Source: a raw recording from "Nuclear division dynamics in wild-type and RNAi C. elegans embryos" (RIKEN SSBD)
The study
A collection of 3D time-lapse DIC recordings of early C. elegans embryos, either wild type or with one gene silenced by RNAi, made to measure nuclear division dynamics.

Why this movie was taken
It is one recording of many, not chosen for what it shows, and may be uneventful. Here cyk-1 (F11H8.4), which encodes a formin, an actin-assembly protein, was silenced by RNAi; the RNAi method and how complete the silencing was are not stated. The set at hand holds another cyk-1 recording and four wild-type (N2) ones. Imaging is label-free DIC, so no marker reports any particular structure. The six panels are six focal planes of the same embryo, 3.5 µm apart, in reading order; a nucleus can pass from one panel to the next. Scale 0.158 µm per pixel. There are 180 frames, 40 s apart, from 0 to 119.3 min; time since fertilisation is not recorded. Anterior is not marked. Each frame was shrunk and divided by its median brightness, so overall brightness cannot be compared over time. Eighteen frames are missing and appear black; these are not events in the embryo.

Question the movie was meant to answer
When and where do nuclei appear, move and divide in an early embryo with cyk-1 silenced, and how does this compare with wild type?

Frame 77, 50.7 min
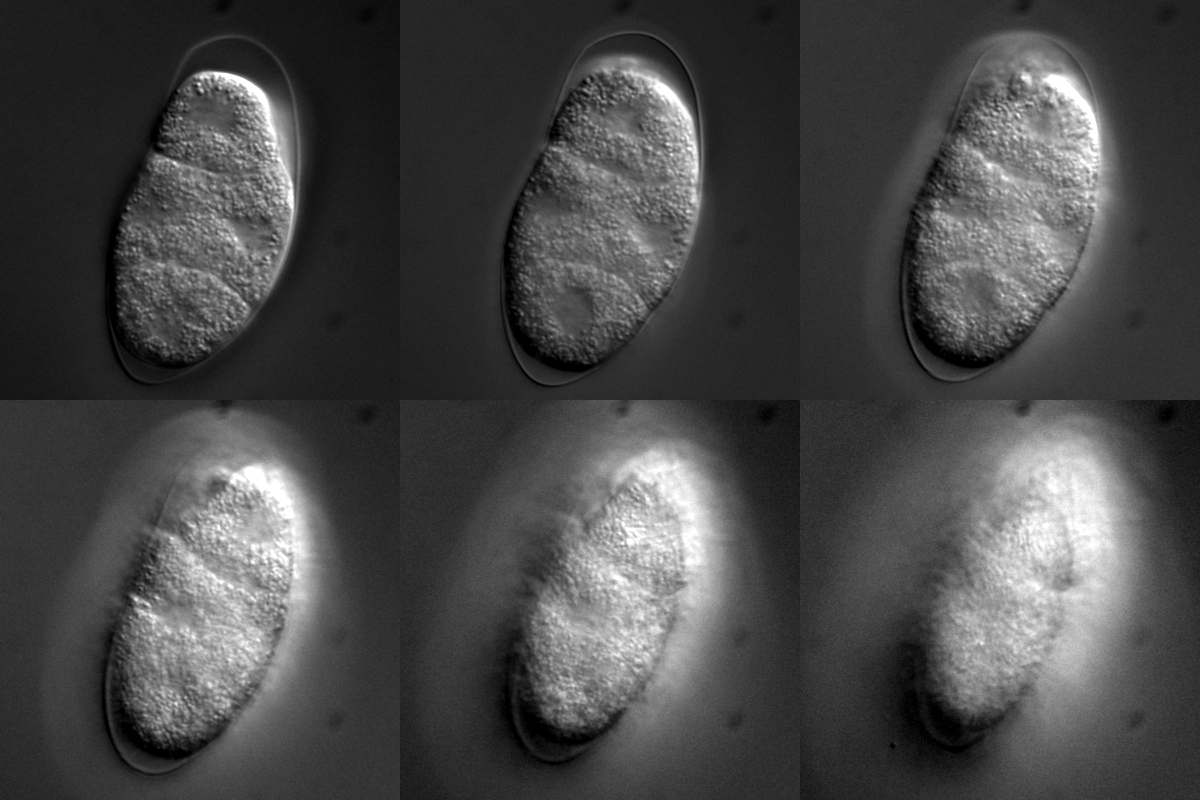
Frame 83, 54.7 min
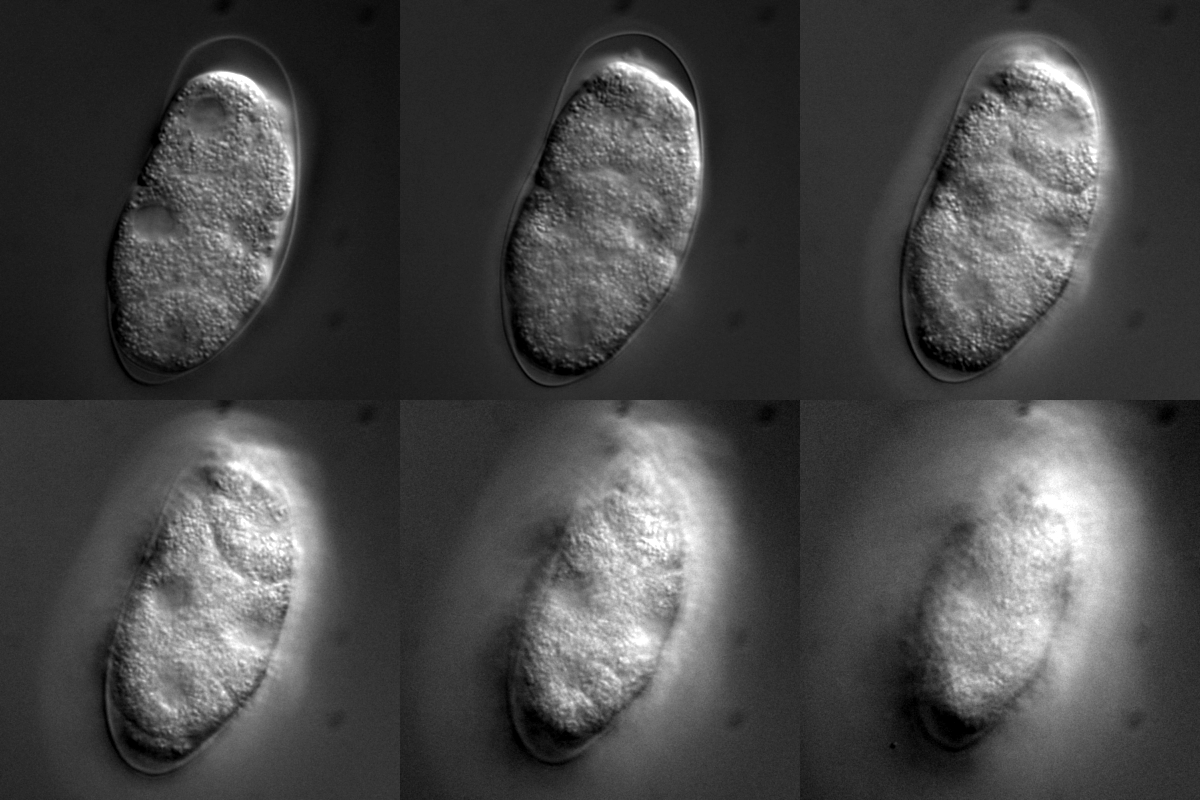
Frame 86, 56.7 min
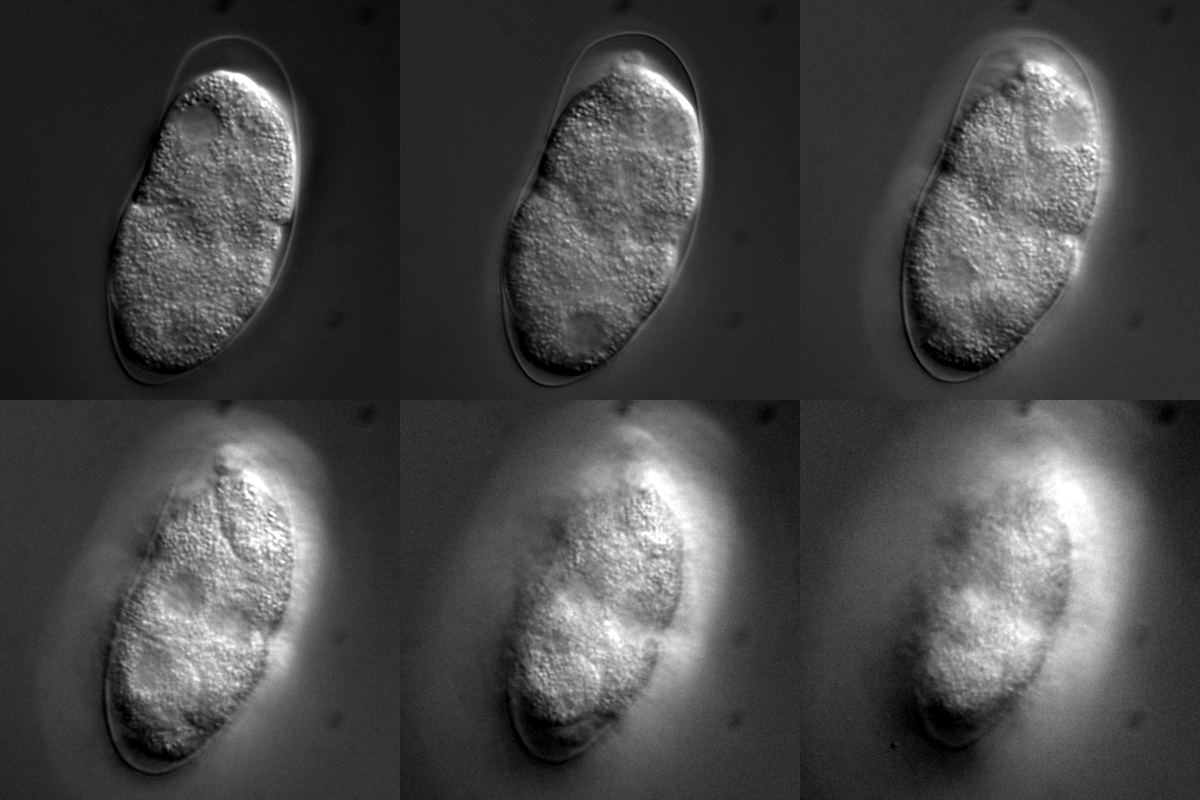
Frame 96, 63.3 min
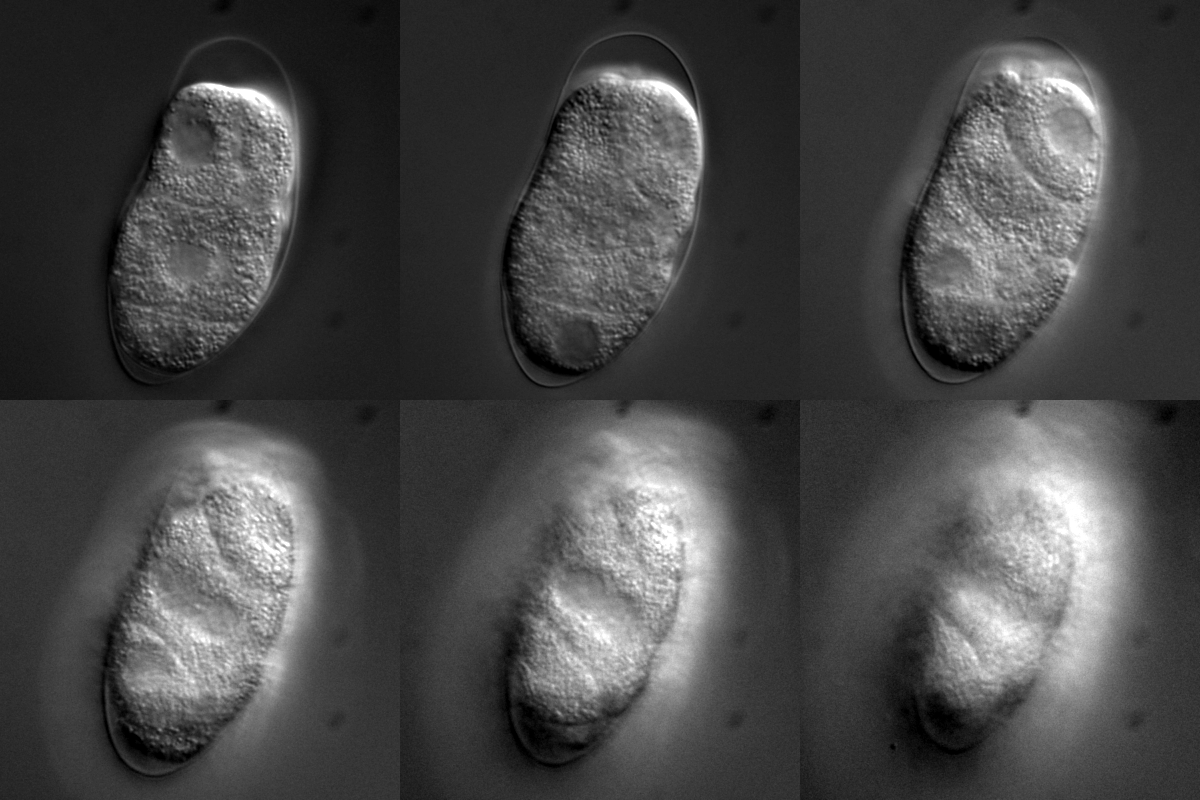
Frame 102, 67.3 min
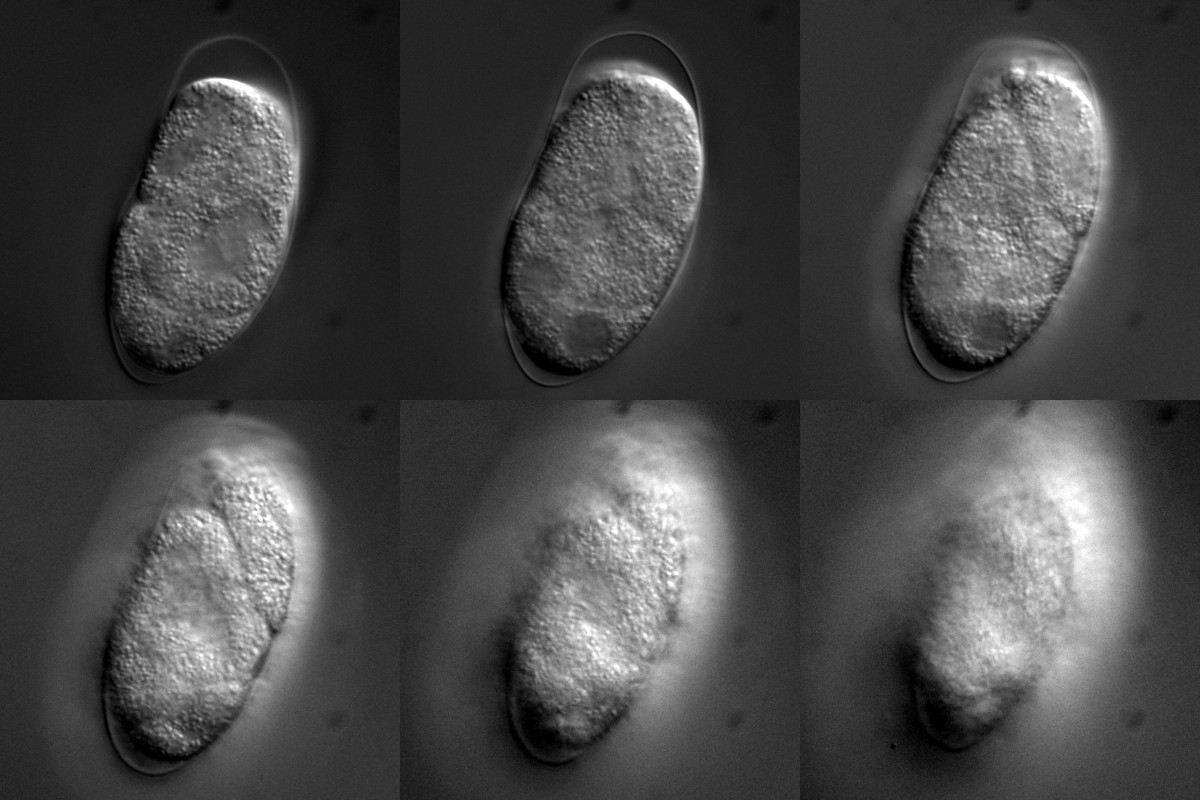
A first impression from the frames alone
A posterior cell-cycle delay appears and grows although the first division failed and compartments are not shown to be sealed. The first two nuclei break down together, yet the posterior lags by two to three minutes in the third mitosis, about four in the fourth and some eight to ten in the fifth. Wild-type P1 delay is known, but here both regions descend from one shared cytoplasm that should even out diffusible regulators. Inference: PAR polarity or its downstream gradients may survive in the shared cytoplasm and act once nuclei are far apart, or partial membranes may isolate regions. That two close central nuclei were synchronous and dispersed ones were not fits either idea.

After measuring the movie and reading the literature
Posterior lag follows a failed first division
In one worm embryo whose first division failed, the two nuclei next broke down together, and in the three following rounds, as dividing membranes formed, the rear nuclei fell behind, as rear cells also do in normal embryos.

The tests that would settle the cause (loss of PAR polarity, PLK-1 or cyclin reporters, cell volumes, mixing across the septa) were not and could not be run here. What follows rests on one embryo.

The timing claim holds in it. The first furrow forms and regresses, and the two nuclei return to mid-embryo. Both are intact at frame 47 and gone at frame 49, a lag of 1.3 min or less. In 3 of 3 later rounds the posterior is late: 2-3 min in the third mitosis, 4-5 in the fourth, 7-13 in the fifth. The fifth is scored by eye only, and one of the last nuclei lies at mid-length.

The premise of one continuing shared cytoplasm does not hold for the later rounds. After the second mitosis septa form, visible across four planes by frames 73-74, giving an anterior cell, a two-nucleus central cell and a posterior cell. Small openings cannot be excluded.

A growing lag is also ordinary. In the one wild-type embryo I timed it is about 2, then 6.5, then up to 16 min. The mutant series resembles this displaced by one round, a comparison chosen after seeing the data; round for round the mutant lag is smaller. The other cyk-1 embryo completed its first division, so the failure is not replicated.

Several measurements cut against a tidy account. The two central nuclei, said to be synchronous, differed by 1.3-2 min within one compartment, and one preceded the anterior nucleus. A central nucleus was late in round four. The posterior septum was still incomplete at frames 62-66 and closed only minutes before the third mitosis. So sealing alone does not explain the third-round lag. Gradients, centrosome position, cell size and partitioned regulators all remain possible.

Artefacts: each panel is a single focal plane, not a projection or average. Nuclei can leave a plane and mimic breakdown, so neighbouring planes were checked; 3.5 um spacing and 18 black frames still limit each time to about one frame, more near frames 48 and 76. Median scaling cannot shift timings. The texture index failed on several nuclei.

Known work attributes AB-P1 asynchrony to PLK-1, cyclin B3, a replication checkpoint and size (PMC7859328, PMC4309120). What may be new is only that the lag vanished for a round after failed cytokinesis and then returned. The source paper was unavailable and my literature access limited. I rate it a new case of known behaviour.

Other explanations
(a) Position-dependent timing within incompletely divided cytoplasm (about 30% as a contributor in round 3). For: central-left broke down f72 and posterior f76-78 though their space was open at f62-66; central-left and central-right differ inside one compartment. Against: septa were visible in the last minutes, and rounds 4-5 occur with septa.
(b) Cell size alone (about 25% as sole cause; volumes not measured). For: the posterior cell looks smaller; duration rises as volume falls. Against: the large two-nucleus central cell was not clearly earlier than the anterior one.
(c) Scoring error (<10% for rounds 3-4 together; higher for the exact round-5 figure). The round-3 lag is only 3-5 frames with f76 missing.
(d) Freely mixing shared cytoplasm in rounds 4-5: <10%; septa cross planes 0-3, but small openings are below DIC resolution and the deepest planes are too blurred.
(e) Ploidy or damage delay after failed cytokinesis: not tested, not excluded.

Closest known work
Nearest opened: PMC7859328 (passages), review: P1 divides about 2 min after AB through checkpoint, PLK-1 and cyclin B3. Same direction of lag; differs in that the first division is normal. Left as new: one embryo in which the lag was lost for a round after failed cytokinesis and then reappeared.
PMC4309120 (passages): wild-type breakdown timing; intervals lengthen with generation, most steeply with falling volume in C and P lineages; equal-sized AB/P1 are more synchronous. No cytokinesis failure.
PMC6054530 (passages): cyk-1(ts) gives binucleate cells; EMS and P2 resist; no timing in the passages read.
PMC10355831 (passages): breakdown in the zygote is spatially regulated and begins near centrosomes.
PMC7255879 (abstract only): unequal cyclin B3 at 2-4 cells. PMC11536048 (abstract only): cell-type differences in cytokinesis mutants.
PMC4033775 not in the open collection. Work on cleavage-blocked embryos and separated pronuclei is recalled, not retrieved: leads only, and the case may already be in print.

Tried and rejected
Texture tracking as the sole clock: worked for large isolated nuclei, failed on deep, small or edge ones. Compartments open throughout: rejected on checks. Second cyk-1 embryo as a replicate of failure: rejected, its first division succeeded. Frame-by-frame septum closure: requested but pictures were no longer shown, so closure is dated only from checks. Cell volumes: not measured.

